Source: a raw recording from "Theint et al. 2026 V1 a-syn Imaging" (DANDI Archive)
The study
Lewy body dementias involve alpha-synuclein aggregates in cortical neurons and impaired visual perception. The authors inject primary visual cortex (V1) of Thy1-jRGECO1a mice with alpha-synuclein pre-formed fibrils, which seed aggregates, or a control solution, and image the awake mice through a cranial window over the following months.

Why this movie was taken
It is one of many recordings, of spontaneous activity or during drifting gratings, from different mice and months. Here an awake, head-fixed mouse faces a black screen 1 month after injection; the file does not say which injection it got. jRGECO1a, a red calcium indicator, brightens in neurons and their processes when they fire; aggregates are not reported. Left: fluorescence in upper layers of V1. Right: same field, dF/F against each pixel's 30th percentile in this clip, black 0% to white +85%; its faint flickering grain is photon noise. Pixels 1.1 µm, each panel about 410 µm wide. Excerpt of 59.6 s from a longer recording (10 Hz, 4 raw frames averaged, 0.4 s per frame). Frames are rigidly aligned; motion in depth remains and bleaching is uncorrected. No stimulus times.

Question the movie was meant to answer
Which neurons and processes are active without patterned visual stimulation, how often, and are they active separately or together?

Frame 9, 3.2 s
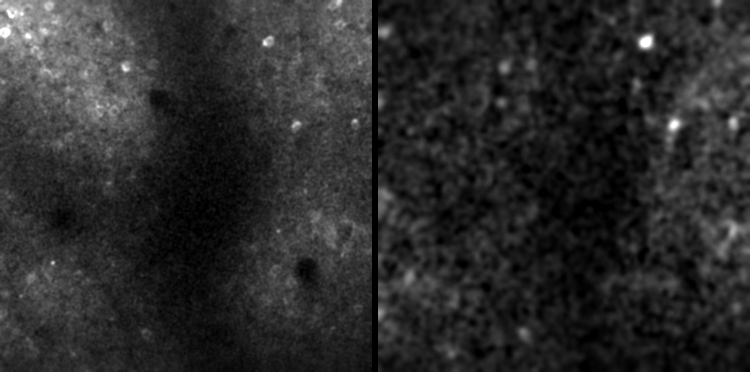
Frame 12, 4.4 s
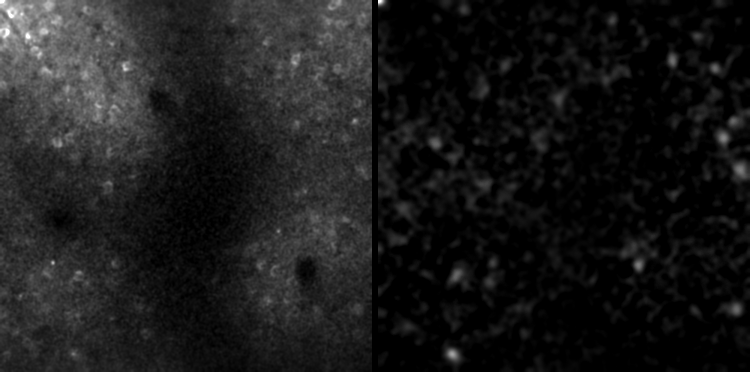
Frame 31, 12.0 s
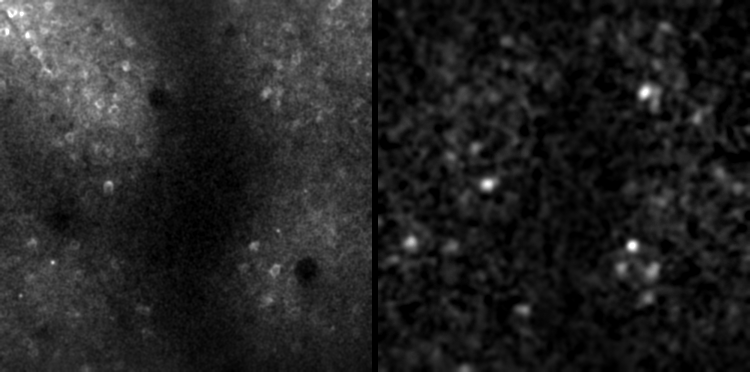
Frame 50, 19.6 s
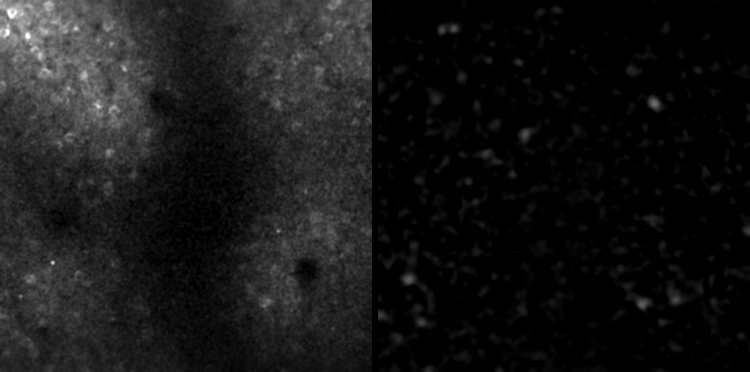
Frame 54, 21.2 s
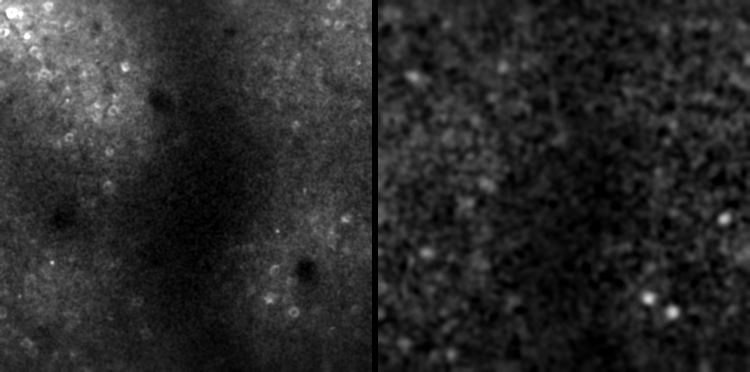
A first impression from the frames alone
Shared neuropil rises come in short runs spaced 0.8 s apart, the shortest interval these frames can resolve. Seen (notes): neuropil peaks at 3.2, 4.0, 4.8 and 5.6 s, at 24.0 and 24.8 s, at 45.2 and 46.0 s, and at 49.6, 50.4 and 51.2 s, with pauses of several seconds between runs. Neuropil also rises at 40.0 and again at 40.8 s around a one-frame drop. The overall mean interval is about 2.3 s. Known: with 0.4 s frames no peak-to-peak interval can be shorter than 0.8 s, so chance local maxima can also sit there. Inference: the runs may be packets of a rhythm near 1.25 Hz, or an undersampled faster one, such as a cortical rhythm of quiet wakefulness or breathing-linked drive or movement. The notes treat the rises as irregular.

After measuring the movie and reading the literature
Background flicker without a demonstrable 0.8-second rhythm
The whole visual-cortex field really does brighten and dim together from frame to frame, but its 18 rises spaced 0.8 s apart are about the 16 that irregular activity would give at this frame rate, so no brain rhythm is shown.

Two tests that the question needs could not be run: intervals in the raw 10 Hz recording, and comparison with breathing, pupil or LFP. What follows concerns one 59.6 s excerpt from one mouse, with five other movies as comparison.

The first reader saw the shared neuropil brighten in short runs 0.8 s apart and suspected packets of a rhythm. The observation holds: the field mean peaks at all 13 listed times. The flicker is common to the field. None of 400 blocks opposes it, the dim vessel shadow carries it at about four fifths of the fractional size, and it persists when cells are masked out. Five of five other movies flicker similarly.

It is unlikely to be gain: six of six steady, unsaturated puncta stay flat while the field rises and falls, although within the listed runs alone the puncta are too noisy to decide. In-plane displacement does not predict it, but frames resemble the mean image less when the field is bright (r=-0.68), so some depth motion remains possible. That it is neural calcium is inference.

The rhythm is not supported. Averaging into 0.4 s frames makes 0.8 s the shortest possible interval, so the processing alone puts many intervals there. The movie has 18 among 48 maxima; surrogates with the same spectrum average 16, with equally long runs. There is no line at 1.25 Hz. The tests are not blind: they find injected bursts of one SD 95% of the time, half-SD bursts 55%, and the spectrum finds the 4 s stimulus cycle in the gratings movie. Against this reading, prominent peaks show six such intervals where 2.4 are expected, p=0.015, or 0.15 after correcting for threshold, and this movie has the most fast power of the six.

Fast falls need no special cause. Thy1-jRGECO1a half-decay in V1 is 110-180 ms (PMC6181368), and unstructured drive through such a decay predicts this movie's lag-1 autocorrelation without fitting. Two other movies are slower than that predicts, so the drive is not white everywhere. A 3-4 Hz rhythm would be cut to about a quarter or less by averaging, so it is neither shown nor excluded.

Coherent neuropil fluctuation in awake V1 is known (PMC5519560), and awake Thy1-GCaMP6 mice lack the ~1.5 Hz peak of anaesthesia (PMC5648115). Nothing new is established. The source paper could not be opened, the injection is unknown, and nothing here bears on alpha-synuclein. Irregular shared activity is about 75% likely; a true rhythm, slow or aliased, about 14%.

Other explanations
(1) Intermittent rhythm near 1.25 Hz: about 8%. For: prominent-peak excess 6 vs 2.4, most >=1 Hz power of the six movies (13% vs 3.5-7%). Against: corrected p=0.15, no spectral peak, +-1 SD bursts would be found 95% of the time. +-0.5 SD bursts would be missed about half the time.
(2) Undersampled 2-5 Hz rhythm (V1 bouts, breathing): about 6%. For: 5 Hz V1 bouts occur (PMC12894671). Against: averaging passes 0.27 of amplitude at 3.75 Hz (alias 1.25 Hz), 0.25 at 2 and 4 Hz, 0.18 at 3 Hz, 0 at 5 Hz; bouts last about 0.5 s. Not testable here.
(3) Depth motion as main cause: about 8%. For: similarity to the mean image falls as the field brightens, r=-0.68 here and -0.22 to -0.70 in the other five. Against: |r|<=0.08 with in-plane shift or step, 0 of 400 blocks change sign, 6 of 6 puncta do not follow the field. Brighter diffuse neuropil and active cells could also lower similarity (inference). Out-of-plane motion was not measured.
(4) Laser or detector gain: about 2%. Puncta slopes near 0 in 6 of 6, static-structure contrast slope 0.66 where gain predicts 1. In the other movies 60 of 78 puncta exclude slope 1 and 18 do not. In the listed runs alone puncta are inconclusive: 0.040+-0.036 and 0.058+-0.061 against 0.071 for the field.

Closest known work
Nearest: PMC5519560 (passages opened). Same: spatially coherent neuropil fluctuation in mouse V1 two-photon, patch correlation about 0.67 in quiet wakefulness, high over at least 200 um. Differs: OGB/GCaMP6s, noise correlations around gratings, no interval analysis. Left as new: nothing established, only a negative interval test in a jRGECO1a mouse.
PMC5648115 (passages opened): Thy1-GCaMP6 widefield; a ~1.5 Hz calcium peak under anaesthesia is absent awake. Same: shared cortical calcium without a ~1 Hz peak awake. Differs: widefield, representative mouse.
PMC9950142 (passages opened): field-of-view and neuropil two-photon signals track LFP in Thy1-GCaMP6f, slow oscillation about 0.9 Hz; awake running and resting left for future work.
PMC12894671 (passages opened): spontaneous 5 Hz V1 bouts, median about 0.5 s, voltage imaging; not resolvable here.
PMC6181368 (passages opened): Thy1-jRGECO1a half-decay 110-180 ms in V1, explains one-frame falls.
PMC4846379 (passages opened): AAV jRGECO1a half-decay 390 ms.
PMC8643497 (passages opened): striatal PFF, S1 cell correlations raised during whisking, not when stationary; no rhythm.
PMC5604087 (abstract only): interictal-like events in GCaMP6 lines; not tested against this movie.

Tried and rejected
Poisson shot-noise null at 0.5-3 events/s: rejects main (corrected p 0.000-0.018) and several other movies, because sparse noiseless events make few maxima, and its tau grid stopped at 0.2 s; replaced by dense-drive nulls. It does show the drive is not sparse isolated events. The slower AAV decay (tau 0.56 s) plus white noise also fits main (18 vs 16.2), so interval statistics do not by themselves fix the decay. Saturated bright cells as static puncta: dropped, display clipping gives negative slopes. Raw 10 Hz frames were not available.

